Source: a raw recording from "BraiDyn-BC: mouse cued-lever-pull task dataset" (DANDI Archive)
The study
A database pairing wide-field cortical calcium imaging with behavioural measurements in 25 mice over 15 sessions. Water-restricted, head-fixed mice learn to pull a lever with the right forelimb within 1 s of a tone and hold it for water.

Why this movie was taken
It is one excerpt of many, not chosen for what it shows. Female VGluT1-Cre::Ai162 mouse VG1-GC#129, 174 days old, awake, training day 14. GCaMP6s in excitatory neurons reports population calcium, not single cells, through intact skull. Olfactory bulbs top, visual cortex bottom, left hemisphere left. Left panel: blue-excited fluorescence, fixed contrast. Right panel: blue minus violet dF/F against each pixel's 25th percentile in this clip, -5.3% (black) to +24.0% (white); some blood-flow signal remains on vessels. Each frame averages 9 raw frames (about 0.3 s); clip 0-59.4 s; spatial scale not recorded. Tones at 3.8 and 20.6 s (successful pulls; water 4.3, 21.3 s) and 34.3 s (pull too short, no water). Pulls also occur without tones throughout; licks are recorded intermittently until 37.5 s. Load-sensor movement (2 s means) is highest at 4-6, 24-26 and 34-36 s.

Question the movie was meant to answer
How does activity across the dorsal cortex relate in time and place to tones, pulls, licking, water and body movement?

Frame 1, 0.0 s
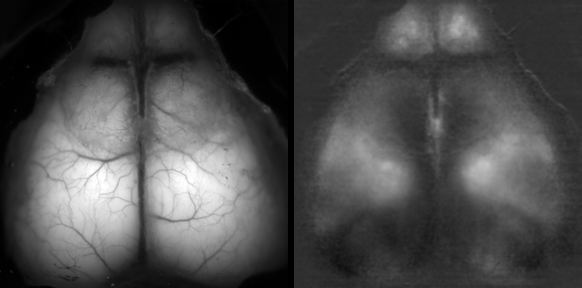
The system is the dorsal cortex of an awake, head-fixed mouse, with olfactory bulbs in front, frontal and motor areas behind them, then somatosensory cortex, with visual cortex at the back and retrosplenial cortex along the midline. Excitatory neurons carry GCaMP6s, so when a population spikes, calcium enters and fluorescence rises; the signal halves in roughly 0.4-0.7 s in other GCaMP6s mice (PMC4177405), so each frame blends recent with current activity. In other work, thalamic input and callosal and other cortico-cortical links make the two hemispheres rise and fall together, and movement recruits much of the cortex. The experiment asks how tone, right-forelimb pull, licking and water each add to that pattern in a mouse already trained for two weeks.

Before the first tone, the cortex is already active. Calcium is raised by about 10-14% in matching territories of both hemispheres, strongest in a medial focus that probably lies in limb or trunk somatosensory cortex and in a band running from it through probable forelimb toward face cortex. Medial frontal, retrosplenial and much of visual cortex sit near baseline. A lever pull and a lick contact are recorded at 0.1 s, but so high a level within this first 0.3 s frame was probably built up by earlier movement. The near-symmetry suggests bilateral body and orofacial drive rather than right-forelimb input alone. The olfactory bulbs are also raised, perhaps with sniffing. Signal along the midline sinus is probably residual blood flow or brain motion.

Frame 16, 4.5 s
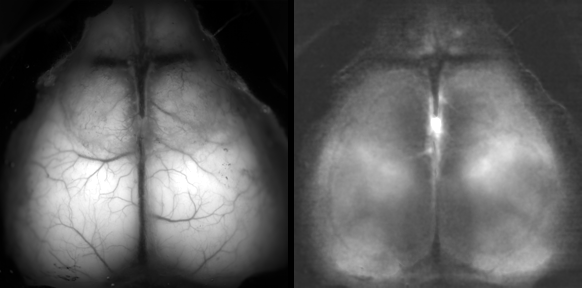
The somatosensory cortex passes from sustained activity, through a partial decline, into broad cortical activation as the first rewarded pull begins. The paired limb foci hold near 10-13% until about 2.4 s, through licking recorded at 0.9-3.1 s, then ease to 6-9% by 3.9 s. The olfactory bulbs lose most of their signal by 1.2-1.5 s while licking goes on, so licking alone does not keep them active. Visual cortex dips at 1.5-1.8 s and then rises in both hemispheres from about 2.1 s to 3.6 s. Since this rise begins before the 3.8 s tone, it is not a response to it; arousal, eye movement or spontaneous activity is more likely.

No jump follows the tone at 3.9 s. It comes in the next frame, at 4.2 s, as the pull starts and licking resumes, and by 4.5 s calcium is up across frontal, somatosensory and posterior cortex. The rise is therefore better timed to movement than to the tone, although pull, licking and water at 4.3 s overlap. The strongest cortical focus is a right-sided band in probable forelimb cortex (about 19% against 16% on the left), although a right-forelimb pull should chiefly engage the left, so left-body or postural movement probably contributes. The intense midline sinus signal starts with the pull, which suggests that blood flow or brain motion adds to the rise.

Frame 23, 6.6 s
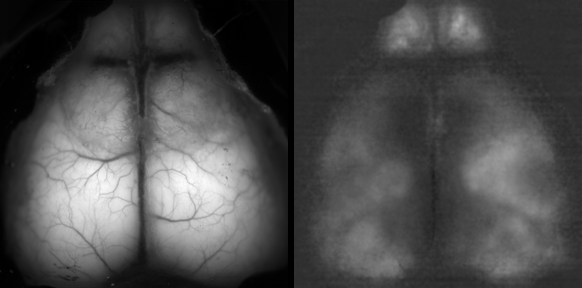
The cortex leaves its shared, movement-related state and breaks into regional activity, while the olfactory bulbs become strongly active. Somatosensory calcium stays high to about 5.1 s, then falls as licking ends at 6.3 s and body movement drops from its 4-6 s peak. Lever pulling is recorded to 7.4 s, so the pull itself does not hold the broad activation up. Frontal cortex fades close to baseline by 6.6 s, but right somatosensory cortex stays clearly stronger than left, extending back and laterally toward probable whisker cortex. This is longer than indicator decay alone should sustain, so continuing left-sided sensory input or posture is plausible. Visual cortex retains paired patches, now separated from somatosensory cortex by a quieter band.

Both bulbs rise from 4.8 s, about half a second after pull and water, and remain high through 6.6 s, with patchy hot spots, while cortex declines. Their excitatory mitral and tufted cells are probably being driven by sniffing, since their firing and calcium follow the sniff rhythm in other mice (PMC7378796). Water, licking and pulling overlap here, and respiration was not measured.

The midline signal dips, rebounds at 6.3 s and nearly vanishes by 6.6 s. That, with tissue edges standing out at 4.5-5.4 s, favours brain motion adding to the earlier broad rise.

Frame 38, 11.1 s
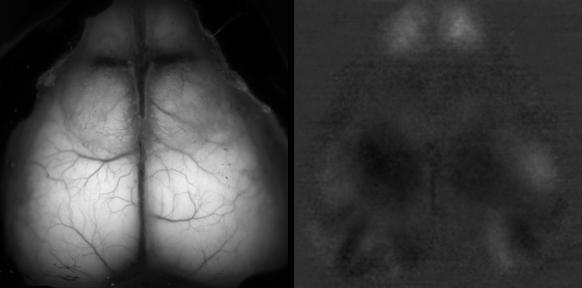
The cortex winds down after the first trial, is re-activated around an uncued pull, and then drops abruptly into a quiet state. The paired limb foci fall close to baseline by 8.4-8.7 s, soon after pulling ends at 7.4 s. Lateral somatosensory cortex, chiefly probable left face cortex, stays up with licking recorded at 7.1-8.6 s, an orofacial link that is plausible but not exclusive.

Visual cortex follows its own course: it falls to or below baseline in both hemispheres at 8.1-8.7 s, returns first on the left at 9.0 s, and is raised on both sides by 9.3-9.6 s, just before or as the 9.5-10.0 s pulls begin. Frontal and somatosensory cortex then climb together to a peak at 9.9-10.2 s. It is strongest in right anterior somatosensory cortex, probably forelimb, at about 15% against 9% on the left, so this right-forelimb pull again lacks the expected left dominance. No tone or water is needed for this rise. By 11.1 s most of it has gone, leaving a faint right lateral focus, probably whisker or face cortex; shared drive seems to have stopped with the pull, and residual blood-flow change could deepen the low medial areas.

Both olfactory bulbs weaken by 8.1 s, strengthen slightly after the pull and remain raised about 7 s after water, so sniffing tied only to water delivery is a less complete explanation. The brief midline flash at 7.2 s falls at the end of the first pull bout and again fits motion or blood flow.

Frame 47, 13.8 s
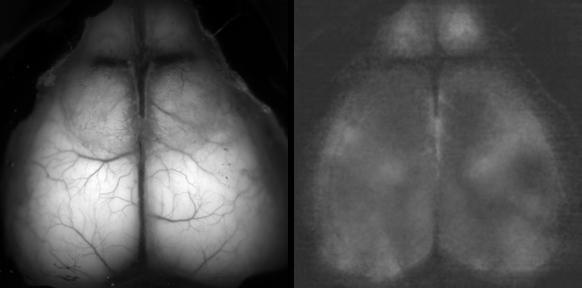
Visual cortex becomes the most active territory between two uncued pulls, and then gives way to a rise that starts along the midline and spreads. A single pull at 11.4 s is followed by only weak lateral frontal, somatosensory and visual activity at 11.7-12.0 s, so a pull need not engage the cortex strongly. By 12.6-12.9 s both visual cortices are raised by about 11-13%, while lateral somatosensory cortex, probably whisker cortex and including the right focus active at 11.1 s, drops to a low. These opposite changes argue against a single global arousal signal; spontaneous visual activity, eye movement or stray light could contribute, but none was measured. A small left anterior-lateral focus, probably face or mouth cortex, persists through 13.2 s, when left visual cortex has faded but the right has not.

At 13.5 s, around the pull at 13.6 s, retrosplenial and medial frontal cortex rise first. At 13.8 s the paired limb foci and lateral somatosensory cortex follow while the midline bands stay up. This order, midline before limb, would suit a change of state leading into movement, with the limb rise reflecting motor drive or sensory feedback. The midline sinus flashes with both pulls, as cortex stays quiet at 11.4 s, so the flash reports motion or blood flow and may inflate the diffuse part. The olfactory bulbs stay raised throughout, with smaller swings than the cortex.

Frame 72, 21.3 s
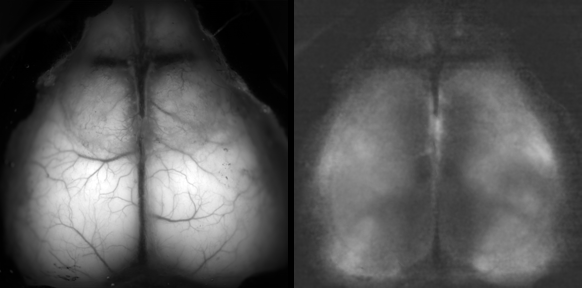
The cortex swings between opposing regional states around uncued pulls, then enters the second rewarded trial already active. A pull at 14.7 s leaves only small paired limb foci, which fade by 15.6 s. By 16.2 s somatosensory cortex lies below baseline in both hemispheres, while retrosplenial, medial frontal and chiefly left visual cortex are raised. The retrosplenial bands strengthen to about 6% by 16.8 s, as the next pull at 16.9 s begins, and by 17.4 s the pattern reverses, with forelimb and limb cortex up and visual cortex low, especially on the right. The midline state therefore leads directly into movement here, and probably marks a pause or preparation rather than simple disengagement. Residual blood-flow change could deepen the somatosensory low.

Lateral frontal and somatosensory cortex are broadly active by 18.6-20.1 s with no pull or lick recorded, so whisking, unlicked orofacial movement or arousal is likelier. This activity is falling when the 20.6 s tone arrives and is lowest at 20.7 s. The cortex then rises from 21.0 s, with licking from 20.8 s and the pull at 21.2 s, rather than directly after the tone. At 21.3 s, as water arrives, visual cortex has strengthened, the right lateral focus has returned, and left and right forelimb territories are about equal. The bulbs sink to baseline before the 16.9 s pull, recover after it, and are weak again by 21.3 s, perhaps reflecting altered breathing before and during a pull. The midline flash again suggests motion or blood flow.

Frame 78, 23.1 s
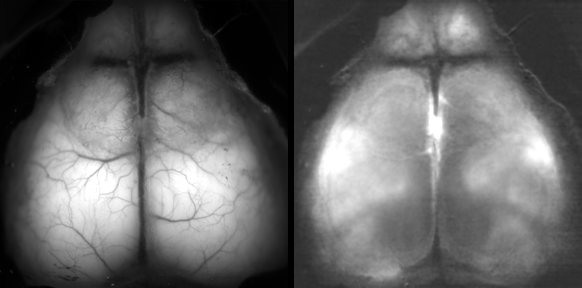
The cortex narrows its activity after the second reward and then surges, about 1.5-1.8 s after water, as licking resumes. At first frontal and lateral cortex fade through 22.5 s, including the right lateral focus, while paired medial somatosensory foci, probably limb or trunk cortex, hold at about 13% almost symmetrically. This fits bilateral body or postural input better than a right-forelimb signal.

The olfactory bulbs recover from 21.6 s and are strong by 21.9-22.2 s. They also rose about half a second after the first water delivery, which fits consumption-related sniffing. But they recovered after the uncued pull at 16.9 s too, so water is not required, and respiration remains unmeasured.

From 22.8 to 23.1 s calcium climbs steeply in lateral somatosensory cortex of both hemispheres, to about 23%, now more extensively on the left, while visual and retrosplenial cortex stay relatively low. Lick contacts begin at 22.9 s, in that same step and before pulling at 23.4 s, so face and mouth input or the motor command for licking is the best-supported driver; it is too late to be a direct tone response. Medial frontal cortex jumps with it. The intense midline flash and outlined vessels and tissue edges suggest that motion or blood flow inflates the diffuse rise, but the paired lateral foci are probably largely neural.

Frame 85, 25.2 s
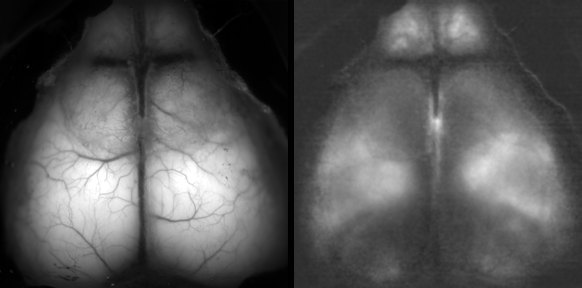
The cortex shifts its peak from lateral to medial somatosensory territory during one sustained bout of pulling (23.4-25.0 s) and licking (22.9-25.6 s). The paired lateral foci peak at 23.1-23.4 s near 24% and sink to about 14% by 24.6 s. They fall more slowly than indicator decay would require, as expected if orofacial input from licking continues at a lower level. At 23.4 s the left forelimb territory exceeds the right (about 24% against 18%), the asymmetry expected of a right-forelimb pull, although it was already present at 23.1 s, before the recorded pull.

From 24.6 s the medial foci, probably limb or trunk cortex, dominate. The right one is stronger and reaches back and laterally toward whisker cortex, so left-sided body or postural input is plausible while the right forelimb still pulls. Frontal cortex fades and visual cortex stays low, although load-sensor movement is among its highest at 24-26 s. In this bout, then, strong movement accompanies a regional pattern rather than cortex-wide activation.

The olfactory bulbs strengthen to about 16% at 24.6 s as the lateral cortex declines, which fits a separate, probably sniff-related drive that lags the movement. The midline signal stays high throughout the pull bout, consistent with motion or blood flow.

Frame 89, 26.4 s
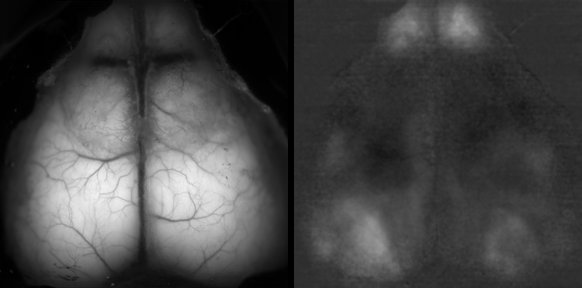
The cortex switches from a body-driven somatosensory state to a visual one as the movement bout ends. Pulling is last recorded at 25.0 s and licking at 25.6 s. The paired limb or trunk foci hold through 25.5 s, weaken at 25.8 s and have nearly gone by 26.1 s, so their decline follows the end of licking more closely than the end of pulling. At 26.4 s the left territory sits at or below baseline, leaving only faint lateral remnants, probably face or whisker cortex. The signal halves in about half a second, close to what GCaMP6s decay permits (half-decay roughly 0.4-0.7 s in other mice, PMC4177405), so an abrupt loss of excitatory drive is enough to explain it. Residual blood-flow change could still deepen the low.

Left visual cortex is rising by 25.5-25.8 s, before the somatosensory foci disappear, and by 26.4 s visual cortex dominates, larger and stronger on the left; the right patch has a quieter centre. This resembles the opposition at 16.2 s, with release from movement-related suppression, eye movement or visual input all possible.

The olfactory bulbs weaken more slowly and are still clearly active at 26.4 s, so they outlast the cortex.

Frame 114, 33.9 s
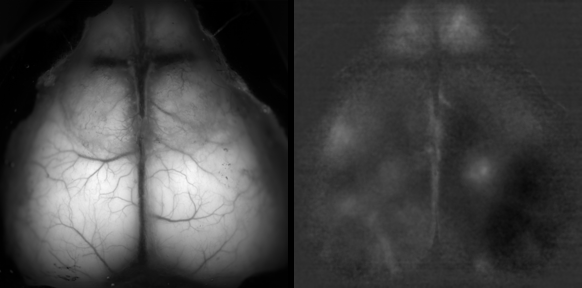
The cortex moves from the paired visual state, through pull-related activation, into an unusually lopsided state just before the 34.3 s tone. At 27.6-28.2 s visual cortex and two retrosplenial bands are raised, most at 27.9 s, while medial somatosensory cortex falls several per cent below baseline. Licking is recorded at 26.9-28.6 s, so licking alone does not recruit somatosensory cortex. The midline state precedes a pull at 28.8 s, around which lateral frontal and face territories rise in both hemispheres, more on the right; the midline flash suggests motion or blood flow inflates it.

Compact paired limb or trunk foci follow at 30.0 s and strengthen to about 6% with the pull at 30.6 s, again beside raised retrosplenial cortex. Visual cortex dominates once more at 31.2-31.5 s. It dominates both before one pull and after another, so it is not simply a post-movement state.

By 32.7 s, with no pull or lick recorded, the limb focus persists mainly on the right, suggesting left-sided limb input. The left anterior-lateral cortex then swings from a low to a focus, probably face or mouth, while right posterior-lateral cortex is depressed. Callosal coupling therefore does not enforce symmetry. The bulbs weaken before the 28.8 s pull and rise after it. They weaken again at 32.7 s and recover by 33.6 s without a tone, pull or water, so none of these is required for such swings.

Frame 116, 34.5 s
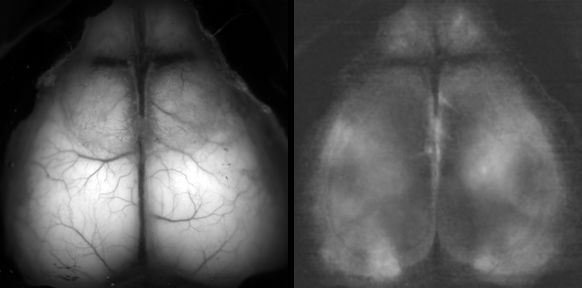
The cortex moves from its lopsided state into bilateral activation around the third tone. By 34.2 s the right limb or trunk focus has spread forward and laterally toward probable forelimb and face cortex, while the depressed right posterior-lateral territory has recovered toward baseline. Each frame averages about 0.3 s, so this first, small step straddles the 34.3 s tone. By 34.5 s, as pulling and licking begin, the forelimb territories have nearly doubled to 10-12%. Lateral frontal, somatosensory and visual cortex are now raised on both sides, strongest in left posterior-medial visual cortex and the right limb region. Probable right whisker cortex remains a quieter island.

Movement is high at 34-36 s, so shared motor, body and arousal drive explains most of the rise better than a purely auditory response, though the small first step could include one. Left somatosensory cortex rises, but the right still leads slightly, again giving no clear right-forelimb signature. The midline flash and sharpened tissue edges begin with the pull and suggest that motion or blood flow inflates the diffuse part.

The olfactory bulbs stay raised, with the right hot spot somewhat weaker, unlike their low state early in both rewarded trials; bulb quieting therefore does not reliably accompany the tone.

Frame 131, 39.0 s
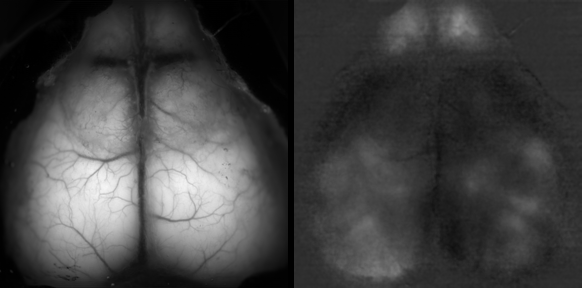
The somatosensory and lateral frontal cortex hold a strong, bilateral activation for about 4 s after the failed pull, then collapse. By 35.1-35.4 s calcium is near 16-21% in the paired limb foci and the forelimb and face territories, while medial frontal and retrosplenial cortex stay lower. Pulls and licks are recorded only at 34.5-35.4 s and 37.1-37.5 s. The cortex eases only slightly between them, to 36.9 s, rises again with the second pull, and stays high to 38.1 s. Recorded pulls and licks therefore explain its two peaks but not the plateau; other body or face movement, with the load sensor high at 34-38 s, or arousal after missed reward probably sustains it. No water came, so reward is not needed. The midline flash at 37.2-37.5 s accompanies the second pull, so motion or blood flow adds to that peak.

Frontal cortex fades first, by 38.4 s, while both somatosensory territories persist. By 39.0 s frontal cortex is below baseline, leaving left visual cortex and small islands elsewhere. The signal halves in about half a second, which fits withdrawal of shared drive at the pace of the indicator, perhaps deepened by residual blood-flow change.

The olfactory bulbs strengthen by 36.0 s, dip at 37.5 s during the second pull and recover by 38.4 s, outlasting the cortex. A rise without water fits sniffing tied to pulling and reward-seeking better than consumption.

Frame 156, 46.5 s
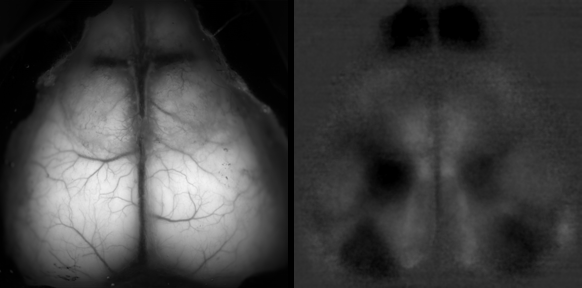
The cortex runs through small uncued pulls at 39.6, 41.4 and 43.6 s, each followed by a brief somatosensory rise, and then withdraws into a quiet, midline-dominated state. No tone or water occurs, no licks are recorded after 37.5 s, and load-sensor movement is low. Paired limb and forelimb foci return at 39.9-40.2 s, just after the first of these pulls, while right visual cortex falls well below baseline. At 41.4 s posterior visual cortex is raised and lateral somatosensory cortex depressed on both sides, and the limb foci reappear at 41.7 s, just after the second.

Retrosplenial bands emerge at 42.6 s and reach about 6-7% at 43.2 s, before the third pull. They give way by 43.8-44.1 s to a lateral rise, mainly on the right, although the right forelimb pulled. The bands return strongly at 45.3-45.9 s as somatosensory and visual cortex drop together. By 46.5 s lateral cortex has recovered, but the limb foci, especially the left, and visual cortex remain low while medial frontal cortex strengthens. This resembles 16.2 s, except that visual cortex is now suppressed too, so retrosplenial and visual activity are separable.

The olfactory bulbs rise slightly about 0.6-0.9 s after each pull, but to ever lower peaks, and are far below baseline, at the display's floor, by 45.6-46.5 s. Less sniffing as the mouse stops licking is a likely reason, and residual blood-flow change could deepen these lows.

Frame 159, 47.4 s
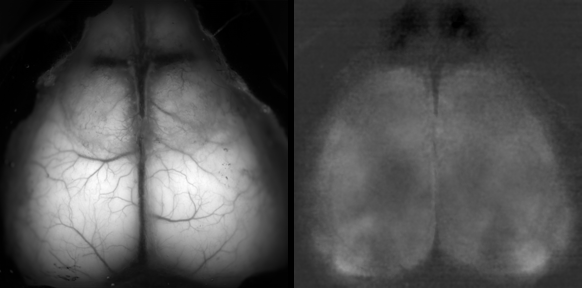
The cortex leaves its quiet, midline-dominated state and re-engages nearly everywhere within about 0.6 s, around an uncued pull at 47.3 s. At 46.8 s retrosplenial and medial frontal cortex stay raised while the low in the limb areas, chiefly the left, spreads laterally, so their opposition persists. By 47.1 s, the frame that ends as the pull begins, the midline bands reach about 7%. Visual cortex recovers along its lateral and posterior margins, probably including higher visual areas, around quieter centres. The limb areas remain low, especially on the left.

At 47.4 s calcium is raised across frontal, somatosensory and retrosplenial cortex. The limb lows are filled, and paired posterior-lateral visual foci stand out, stronger on the right. Midline cortex thus rises before the pull, whereas limb and forelimb cortex rise only with or after it, as around the 43.6 s pull. In another lever-pull study, cortical activity also changed before self-initiated pulls (PMC9671502). So even a spread suggests shared arousal or motor drive rather than limb input alone. A modest midline sinus flash accompanies the pull, so motion or residual blood-flow change could add to it.

The olfactory bulbs begin to recover only at 47.4 s and stay below baseline, so they lag the cortex; renewed sniffing is possible.

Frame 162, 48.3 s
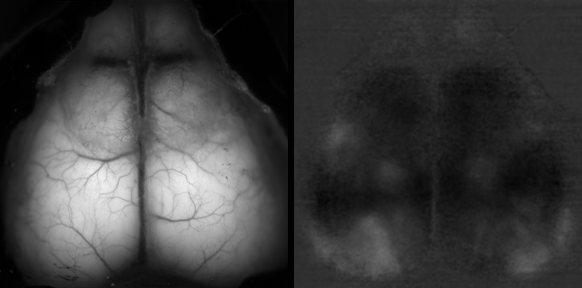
The cortex's re-engagement narrows into somatosensory territory after the 47.3 s pull and then collapses within about a second. By 47.7 s activity concentrates in paired anterior-lateral foci, probably face or mouth cortex and stronger on the left, with bands running back and medially through probable forelimb cortex to the limb areas. This brief somatosensory phase follows the uncued pull by about 0.4 s, so sensory feedback or continuing body and orofacial movement is a plausible driver; no lick, tone or water accompanies it.

Frontal cortex fades first, by 48.0 s. By 48.3 s it and probable whisker cortex lie several per cent below baseline, leaving a weak left face focus and paired limb remnants near baseline. The whisker signal halves in about 0.3 s, at or beyond the fast end of GCaMP6s decay, so residual blood-flow change probably deepens that fall.

Left visual cortex stays raised and its quieter centre fills in as the rest falls, while the right keeps mainly a posterior-lateral patch. This again resembles the visual-somatomotor opposition.

The olfactory bulbs climb from deep below baseline to slightly above it by 48.0 s, about 0.7 s after the pull, and settle near baseline by 48.3 s. That delay matches their rises after earlier pulls, so any renewed sniffing is modest but pull-linked.

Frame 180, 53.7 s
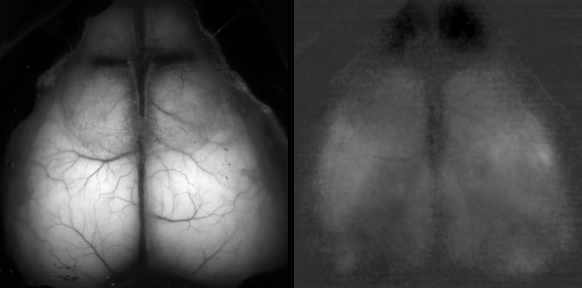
The cortex passes through a near-global low between two uncued pulls, each approached through a midline rise. Paired visual activity at 49.2 s shrinks to the right side by 50.1 s. Medial frontal and retrosplenial cortex rise modestly at 49.5-50.4 s with lateral whisker territory. After the pull at 50.5 s, limb or trunk foci appear at 51.0 s, the right spreading forward and laterally. By 51.9 s nearly all cortex is below baseline, probably from lost shared drive plus residual blood-flow change.

At 52.5-53.1 s medial frontal and retrosplenial cortex rise together, to about 6-10%, around sharply depressed limb areas. Such coupling resembles default-mode-like networks described in awake rodents (PMC3220684). Pulling begins at 53.4 s, and by 53.7 s the limb lows have filled and activity is diffuse, strongest laterally with a small right face or whisker focus. The midline-to-broad sequence of 45-47 s thus recurs and again leads into a pull, so it may be part of how the cortex moves from rest to self-initiated action. This clip cannot tell preparation from a change in arousal.

The olfactory bulbs lie at the display's floor at 50.1 and 52.8 s, come partway back at 51.0 s, after the first pull, and begin to recover again at 53.7 s. They rise with or after somatosensory cortex rather than with the midline bands, so sniffing may be linked to body engagement.

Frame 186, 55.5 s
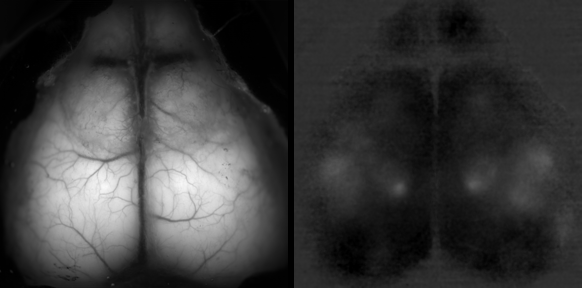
The cortex turns its diffuse rise into a brief, paired somatosensory pulse during a bout of uncued pulling (53.4-54.4 s), then falls quiet, repeating the 47.4-48.3 s sequence without a listed tone or water. By 54.0 s compact limb or trunk foci emerge, each joined to a band running forward and laterally through probable forelimb to face cortex. The bands are strongest at 54.3-54.6 s, reaching about 12% on the left and 8% on the right, while frontal cortex fades. The left excess is what a right-forelimb pull should add, but the right side is active too, so bilateral body movement or coupling between the hemispheres must also contribute.

By 55.2 s the bands have mostly faded, soon after pulling stops, whereas the medial foci persist and weaken only at 55.5 s, alongside lateral patches lying farther back, probably in whisker cortex. Input may therefore have shifted from limb and face to whiskers.

Visual cortex sinks on both sides, left first, so unlike at 48.3 s it does not rise as somatosensory cortex falls; that opposition is not obligatory. The olfactory bulbs rise slightly above baseline at 54.6-54.9 s and drop again with the bands, supporting a link between sniffing and body engagement.

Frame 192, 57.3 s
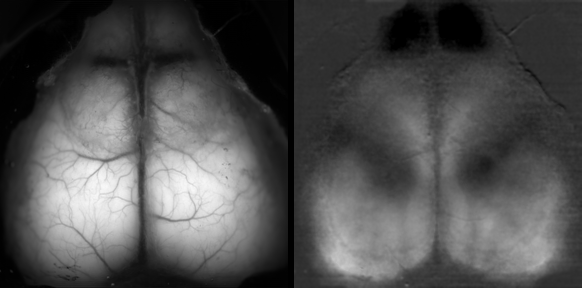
The cortex again rises midline first, without a listed tone or water, this time into strong visual and retrosplenial activity as an uncued pull begins at 57.5 s. The whisker and limb or trunk foci fade to faint remnants by 56.1-56.4 s, while visual cortex sits far below baseline from 55.8 s, so both sensory systems are low together. Retrosplenial bands emerge at 56.7 s while left visual cortex is still depressed. By 57.0 s, still before the pull, medial frontal, retrosplenial and visual cortex are raised on both sides. At 57.3 s, a frame that includes the pull's start, the rise spreads through posterior and lateral cortex, strongest at the posterior-lateral visual margins. The limb areas only return to near baseline.

So fast a reversal suggests a shared internal drive, perhaps arousal or preparation for the pull; eye movement or visual input could add to it. Sharpened tissue edges and a slight image shift at 57.0-57.3 s indicate some motion, but the paired regional pattern is probably largely neural.

The olfactory bulbs sink to the display's floor by 55.8-56.1 s and stay there, so cortical re-engagement alone does not recruit them. With the limb areas also inactive, this fits sniffing linked to body engagement.

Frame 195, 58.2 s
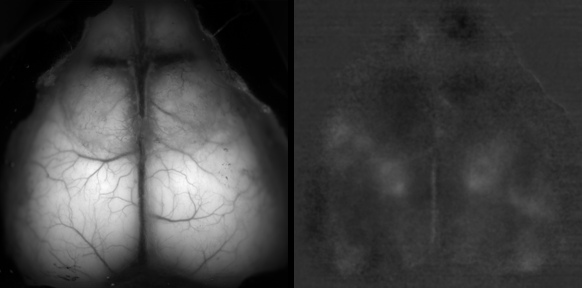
The cortex completes its recurring sequence during pulling recorded from 57.5 s: the posterior-midline rise spreads forward, dissolves, and gives way to paired somatosensory activity. By 57.6 s frontal cortex joins in on both sides while the posterior-lateral visual margins weaken and the limb areas remain relatively low. By 57.9 s this diffuse activity is fading, and a compact focus stands out in each limb or trunk area, the left one already faintly present at 57.6 s.

At 58.2 s these foci have enlarged as frontal cortex slips to or below baseline. The left joins a band toward probable face cortex, and the right has a separate posterior-lateral patch, probably whisker cortex. Growth from small matching sites against a falling background suggests new local input, plausibly body feedback from the ongoing pull, rather than leftover indicator signal. At about 4% on each side it is much weaker than in the 53.4-54.4 s bout and shows no left excess, so similar recorded pulls recruit limb cortex to very different degrees.

The olfactory bulbs recover from their deep low, the left to about baseline and the right incompletely, again about 0.7 s after the pull began. This fits sniffing linked to body engagement, although the left-right difference is unexplained.

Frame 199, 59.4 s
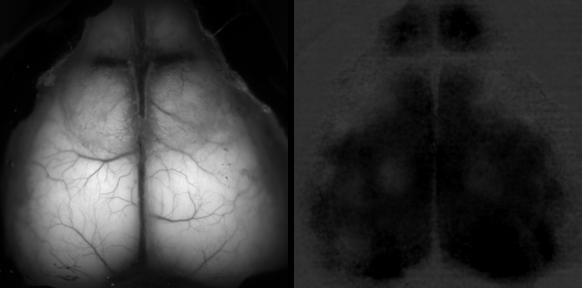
The cortex ends the clip by losing its brief somatosensory pulse and sinking into a near-global low, much like the sequence at 54-56 s. The limb or trunk foci fade sharply by 58.5 s, although pulling is recorded to 58.8 s, so they mark the start of the bout rather than its whole length. Weak lateral patches, probably whisker cortex, outlast the left face focus, the right one broadening at 58.8 s before it fades at 59.1 s. Input may again move from limb and face to whiskers, though whisking was not measured.

Visual cortex falls as this happens, first more deeply on the left, then most extensively on the right by 59.1 s. At 59.4 s most cortex is far below baseline; only faint limb remnants, clearer on the left, and near-baseline lateral frontal cortex escape. Load-sensor movement averages somewhat above the session mean over 58-60 s, so the low cannot simply be called stillness. Shared excitatory drive has probably lapsed after the pull, and a delayed blood-volume increase left by incomplete correction could deepen the low.

The olfactory bulbs also drop deeply by 59.4 s, so their recovery was brief, consistent with sniffing fading after the pull.

